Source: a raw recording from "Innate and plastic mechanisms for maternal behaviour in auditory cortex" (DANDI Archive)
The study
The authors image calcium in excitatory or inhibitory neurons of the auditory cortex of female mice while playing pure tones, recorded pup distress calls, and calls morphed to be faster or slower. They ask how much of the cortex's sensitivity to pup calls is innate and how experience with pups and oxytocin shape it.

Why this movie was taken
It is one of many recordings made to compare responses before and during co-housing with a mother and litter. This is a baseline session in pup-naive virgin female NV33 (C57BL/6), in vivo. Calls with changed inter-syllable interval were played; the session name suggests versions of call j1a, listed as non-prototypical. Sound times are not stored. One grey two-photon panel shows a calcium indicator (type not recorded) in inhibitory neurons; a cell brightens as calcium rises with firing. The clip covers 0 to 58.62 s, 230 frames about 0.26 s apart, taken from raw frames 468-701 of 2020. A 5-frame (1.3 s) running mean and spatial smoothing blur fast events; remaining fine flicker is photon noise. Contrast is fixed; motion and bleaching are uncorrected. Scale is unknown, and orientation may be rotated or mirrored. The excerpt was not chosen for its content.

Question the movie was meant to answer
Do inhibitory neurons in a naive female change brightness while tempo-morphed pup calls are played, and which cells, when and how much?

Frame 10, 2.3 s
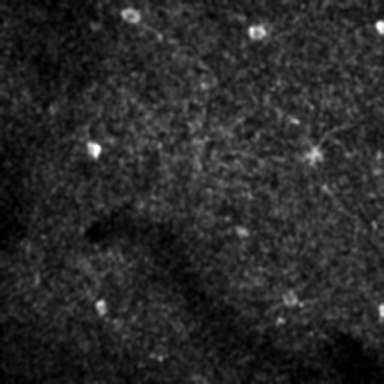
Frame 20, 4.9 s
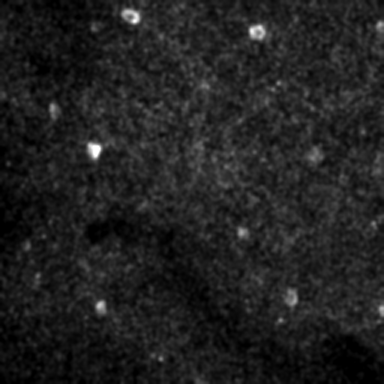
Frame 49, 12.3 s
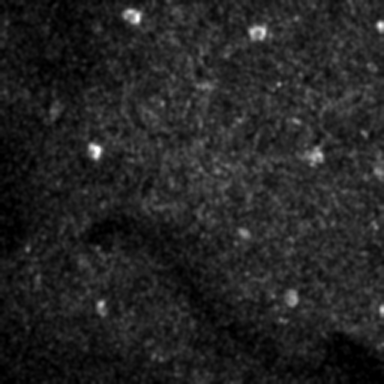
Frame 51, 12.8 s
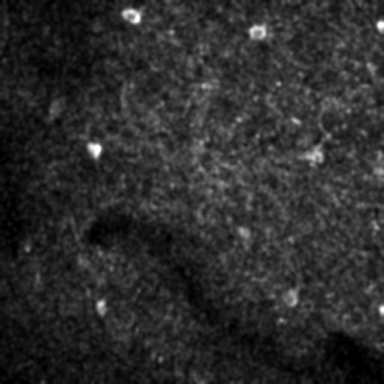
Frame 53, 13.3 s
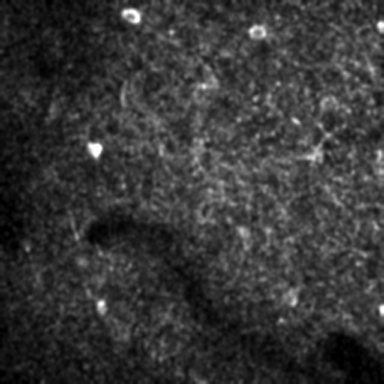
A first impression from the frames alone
Inhibitory neurites gain calcium together on a strict 10.24 s schedule in a pup-naive female. Seen: six haze rises peak near 3.1, 13.6, 23.8, 33.5, 44.0 and 54.3 s, adding brightness almost everywhere with few losses. The mean spacing equals 40 raw frames. Inference: each call probably recruits many interneuron dendrites and axons before any pup experience, giving a broad inhibitory response that most single somata do not show. The grid counted from the start of the recording also allows a trivial cause: if the file joins 40-frame sweeps, a light or settling effect at each sweep start could mimic part of it. The differing size and the lagging somata argue against a purely optical cause.

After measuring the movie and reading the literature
Sound playback probably lights the interneuron fibre mesh
In the auditory cortex of a female mouse that has never cared for pups, the hazy mesh around labelled inhibitory cells brightened for about a second at all six ten-second marks in the clip, probably because a sound was played then, although the sound times were not stored.

What is missing comes first. No sound log, silent trial, movement trace or calcium-insensitive label exists here, so the cause is inferred. One movie of five others goes against the effect.

Inhibitory neurons of auditory cortex are expected to respond to sound. In this naive female the labelled mesh between the somata brightens at 6 of 6 marks spaced 40 raw frames, 10.24 s, from the start of the recording, by 23-80%. Randomly timed bursts, tested over periods of 20 to 60 frames, match this with p=0.003. The timing is regular, not strict: spacings run from 9.7 to 10.5 s, small rises occur off the grid, two events ramp early, and the exact grid line ranks only sixth of 40 alignments.

Across five call movies from three mice, 22 of 30 grid times show the rise: 6, 6, 4, 0 and 6 of 6 in recordings 882, 885, 881, 997 and 668. All positives come from NV33 and NV106. The tone movie follows a 20-frame rhythm, 9 of 11. That rhythm, and two empty grid times in the pitch movie, speak against a joined-sweep artefact. The 5-frame mean blurs onsets but cannot make a 40-frame period, and the excerpts start at different raw frames.

A gain change would raise somata and haze by equal fractions. In the main clip 23 of 45 unsaturated soma-events rise by less than half the haze fraction; the test is weaker in NV106, 19 of 77. A uniform leak fails because neuropil gains 61-194 counts and the darkest areas 6-15. The dark areas do rise by a similar fraction, the reader's refutation test, but 32% of their values are clipped and haze light scatters into them, so this cannot decide. Lateral motion is not larger on the grid in the main clip; axial motion is untested, and in NV41 haze follows image shift.

I keep this: a haze rise locked to probable playback, in two of three mice. That it is neurites, auditory rather than behavioural, broad across calls, or innate is not shown. The claim that most somata stay silent holds in the main clip (4 of 10 locked) but fails in NV106 (12 of 15 with calls, 7 of 8 with tones).

The source abstract already reports untuned inhibition in naive mice; the paper could not be opened. The nearest opened paper, PMC6338468, shows collective neuropil events of a labelled interneuron class in striatum. What is left as new is the place and the playback schedule. It is an expected result of low interest.

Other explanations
1) Behaviour: playback startle, arousal or facial movement drives the haze, 15-20%; no trace to test it (PMC9905016, abstract only, a check, describes this for V1). 2) Trial-locked motion or focus jump, 5%: lateral frame-to-frame shift is not larger on the grid in the main clip (0.086 px on, 0.131 off) and shift does not follow haze (r 0.11), but in 668 it is slightly larger on the grid (0.146 versus 0.130) and in NV41 haze follows shift (r 0.72). Axial shift is untested; the 680 event falls in a 2.5 px excursion, and whole-image template match drops at peaks (e.g. 0.87 to 0.74), as expected if haze structure changes but also if focus shifts. 3) Laser or gain change at trial starts, 4%: opposed by the soma counts and by 2 empty grid times in 881. 4) Light leak, 2%: opposed by the rise scaling with labelled haze. 5) Chance alignment of spontaneous bursts, 1%: p=0.003 with period scan, repeated in 4 other movies. 6) Haze from out-of-focus somata rather than neurites: not separable, compatible with the main explanation.

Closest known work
Nearest opened paper: PMC6338468 (passages). Same: a calcium indicator in one interneuron class gives synchronous field-wide neuropil events, interpreted as collective spiking and distinct from single somata. Differs: striatal cholinergic cells, microendoscope, spontaneous activity. Left as new: only that such a signal in auditory cortex inhibitory cells follows a playback schedule. Others: PMC10345144 (opened, passages): two-photon sound-evoked activity of A1 PV, SOM and VIP cells; neuropil subtracted as contamination. PMC4460767 (opened, passages): tone responses of A1 VIP and PV cells by patch recording. PMC8387235 (opened, passages): auditory-cortex photometry and units in virgins, call responses grow with co-housing; not restricted to inhibitory cells. PMC7677212 (not openable; abstract through the record): the source. PMC9905016 (not opened, abstract): behavioural rival.

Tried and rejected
Gain and leak tests, lateral motion, period scan and shuffles, random-burst simulation with period scan, off-grid null per trial and per-soma grid locking. Vessel or dark-area test undecided because of floor clipping and scattered light. My first claim that most somata generally stay silent was narrowed to the main clip after counting. Averaging and excerpting: a centred 5- or 7-frame mean blurs onsets by 2-3 frames and cannot create a 40-frame period; the clip was not chosen for content and the grid holds in 4 other excerpts with different start frames. Not done: assigning calls to trials (order unknown) and soma lag (saturation).

